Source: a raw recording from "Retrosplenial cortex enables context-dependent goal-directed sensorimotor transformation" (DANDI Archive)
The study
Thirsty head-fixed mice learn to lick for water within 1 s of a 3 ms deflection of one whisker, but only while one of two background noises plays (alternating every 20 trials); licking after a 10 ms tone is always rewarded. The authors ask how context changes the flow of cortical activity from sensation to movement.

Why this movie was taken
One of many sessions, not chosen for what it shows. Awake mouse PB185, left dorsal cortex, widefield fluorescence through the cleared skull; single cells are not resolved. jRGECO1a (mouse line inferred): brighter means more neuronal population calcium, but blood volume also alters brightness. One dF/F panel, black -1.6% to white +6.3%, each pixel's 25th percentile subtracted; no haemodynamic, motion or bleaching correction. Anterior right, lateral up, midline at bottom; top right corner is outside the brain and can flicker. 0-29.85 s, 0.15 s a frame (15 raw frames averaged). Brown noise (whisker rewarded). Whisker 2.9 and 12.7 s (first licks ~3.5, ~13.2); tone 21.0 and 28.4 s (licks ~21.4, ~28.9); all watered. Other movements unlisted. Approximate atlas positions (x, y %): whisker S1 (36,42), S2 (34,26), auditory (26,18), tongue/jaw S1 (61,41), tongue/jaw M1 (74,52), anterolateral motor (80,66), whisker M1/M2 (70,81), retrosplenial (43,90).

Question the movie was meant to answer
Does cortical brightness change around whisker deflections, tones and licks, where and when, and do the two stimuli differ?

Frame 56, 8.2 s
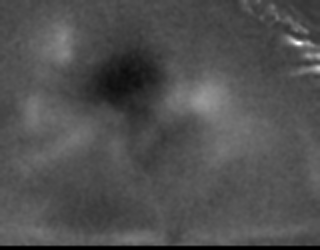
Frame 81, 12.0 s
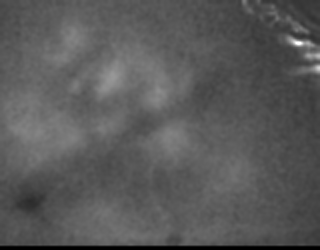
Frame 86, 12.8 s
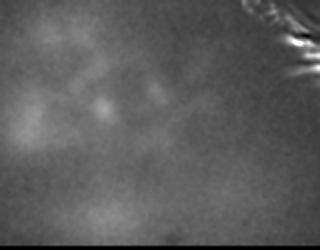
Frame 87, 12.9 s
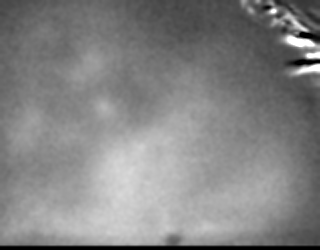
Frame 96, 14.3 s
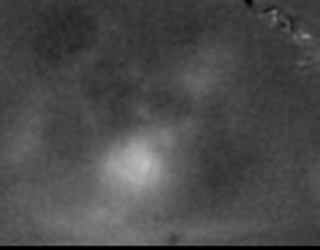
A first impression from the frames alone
A posteromedial trough follows each completed surge and may shift from posterior to anterior. A compact trough occupies almost the same far posteromedial site at 5.1, 17.9 and 22.9 s, roughly 1 to 1.6 s after a lick or the unlisted surge. After the second touch, a retrosplenial trough at 15.0 s lies further anterior by 15.3 s, with the cortex behind it recovering. After the first tone, the posterior trough of 22.9 s is followed by one near mid-retrosplenial cortex at 23.9 s. At 18.8 s deep troughs occupy posteromedial and hindlimb cortex. Inference: reduced firing may pass forward after movement ends. The frames could also show separate troughs, and a similar small trough at 12.0 s had no preceding surge.

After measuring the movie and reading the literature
Dark retrosplenial patches come and go between surges
Small patches near the back midline of a mouse's cortex briefly dim between bursts of activity; in this one recording they were somewhat commoner about 1-2.5 s after a burst, but not in three others, and they did not travel forward consistently.

The tests that would decide this, many trials aligned to filmed movement offset, haemodynamic correction and raw 100 Hz phase maps, could not be run. What follows rests on 30 s excerpts averaged to 0.15 s.

The dark patches are there. At 5.1, 17.85 and 22.95 s the darkest medial-posterior spot lies at one site, but only 1 of 3 is strong. Deeper retrosplenial troughs occur at 15.0-15.75 and 23.7-24.0 s. Local patches appear in 5 of 5 calcium movies from three mice and not in the single tdTomato movie. A calcium origin is likely but inferred; the control mouse did not lick, and motion was judged only by eye.

The link to surges is mixed. In the main movie troughs were commoner 0.75-2.5 s after 4-6 surge ends (+0.20 to +0.23, p 0.03-0.06, uncorrected), though not over 0.3-2 s (p 0.17-0.33). This favours the reader. It did not repeat in three other calcium movies pooled, 16-20 surge ends (-0.09 to +0.04, p 0.34-0.88), where both signs occurred; the pooled test did detect injected troughs in most settings. The same far-posterior site also darkens at 12.0, 19.95, 20.7 and 28.2 s, most at 20.7 s, more than 3 s after a surge.

The forward shift is not consistent. Two runs move forward, 30 to 39% at 15.0-15.3 s and 29 to 40% at 23.7-24.15 s, but the first jumps back at 15.45 s, and the 22.95 s spot recovers before a new trough begins. Over five calcium movies 57 of 184 steps went forward and 54 backward, mean +0.24 +/- 0.51% of width. One other mouse, PB189, was biased forward (+3.2 +/- 1.4); the laser session contains a backward run. Injected waves were clear in the main movie and weaker elsewhere, so a rare wave remains possible. Frame averaging could alias faster rhythms into apparent steps.

The likeliest account is spontaneous regional fluctuation. Fast midline variance was lower in high-activity frames in 5 of 5 calcium movies, but significantly in only 3, not including the main one. The nearest paper opened, PMC10592480, reports varied cortical patterns at rest with variance that falls during locomotion and rises after it; PMC10015011 reports local awake waves of mixed direction, and PMC9876570 retrosplenial deactivation around ripples. Cause and mechanism are untested here. The passages read of the source paper do not describe these troughs. What is left as new is a post-surge excess in one movie that did not repeat.

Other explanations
1. A trough tied to surge end, with no travelling: about 12%. For: main-movie excess 0.75-2.5 s after surge end. Against: absent in 3 others pooled; uncorrected choice of window; a dark frame followed within 2 s for 3 of 5 surge ends here, against 0.87 of random quiet windows (this last comparison is loose because a surge or clip end can interrupt the window).
2. A consistent posterior-to-anterior wave after movement: about 4%. For: two runs here, PB189 bias. Against: 57 versus 54 steps; no significant lag asymmetry in any calcium movie (p 0.07-0.74); backward run 36 to 27% at 15.2-15.7 s in the laser movie. Sensitivity was uneven: injected forward troughs gave +4.8 +/- 1.0 in main, but only +0.5 to +2.1 elsewhere, so a rare wave is not excluded.
3. Blood volume as sole cause: about 5%. For: no correction; vessels brighten at 6-8 s; the tdTomato movie also had a raised rate 0.75-1.5 s after its whole-field rises (0.24, 21 frames). Against: patches change within a 0.15 s frame and are areal, not vessel-shaped.
4. Motion or light: under 4%. My registration check failed, so this rests on appearance only.
5. Ripple-linked retrosplenial deactivation may cause some troughs; untestable here.

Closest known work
Nearest: PMC10592480 (Shahsavarani 2023, opened, passages). Same: red-shifted calcium widefield in awake mice, strong changing regional patterns at rest, variance lower in locomotion, rising after offset, invisible in averages. Differs: frontal emphasis, locomotion not licking. Left as new: only a description of retrosplenial dark patches in this task, and an unreplicated post-surge excess in one movie.
PMC7758730 (opened, passages): widefield calcium in a task; 3-6 Hz power, retrosplenial included, higher before misses and lower after reward. The last point would predict fewer, not more, fluctuations after reward. Differs: power, not trough maps.
PMC10015011 (opened, passages): awake voltage waves local, complex, broad in direction. Differs: voltage, no task.
PMC9876570 (opened, passages): awake ripple-related voltage deactivation strongest in agranular retrosplenial cortex. Differs: ripple-locked, voltage.
PMC12894671 (opened, passages): 5-Hz V1 and retrosplenial voltage oscillations.
PMC9376099 (opened, passages; abstract seen): visually evoked 3-6 Hz waves run caudally.
PMC8285666 (abstract only): orofacial suppression before delayed licking; other place and time.

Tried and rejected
Midline space-time plots: no consistent slope by eye. Lag correlation: no significant asymmetry. Registration failed and was discarded. Surge thresholds and windows varied: the main-movie result changes with the window, so my earlier statement that it shows no enrichment is withdrawn. Averaging: the clip is 15 raw frames averaged, so 3-6 Hz activity is attenuated or aliased and could create apparent steps; halving the laser movie's rate kept forward and backward steps balanced (9 vs 12, then 4 vs 4), but this does not test aliasing fully. Subtracting the cortical median can deepen apparent troughs while other areas are bright; named troughs at 15.0, 23.7 and 23.85 s are also dark in absolute dF/F, the 12.0 s one is not (-0.04%). The 25th-percentile baseline only fixes the zero level. The 30 s excerpt limits the surge count.

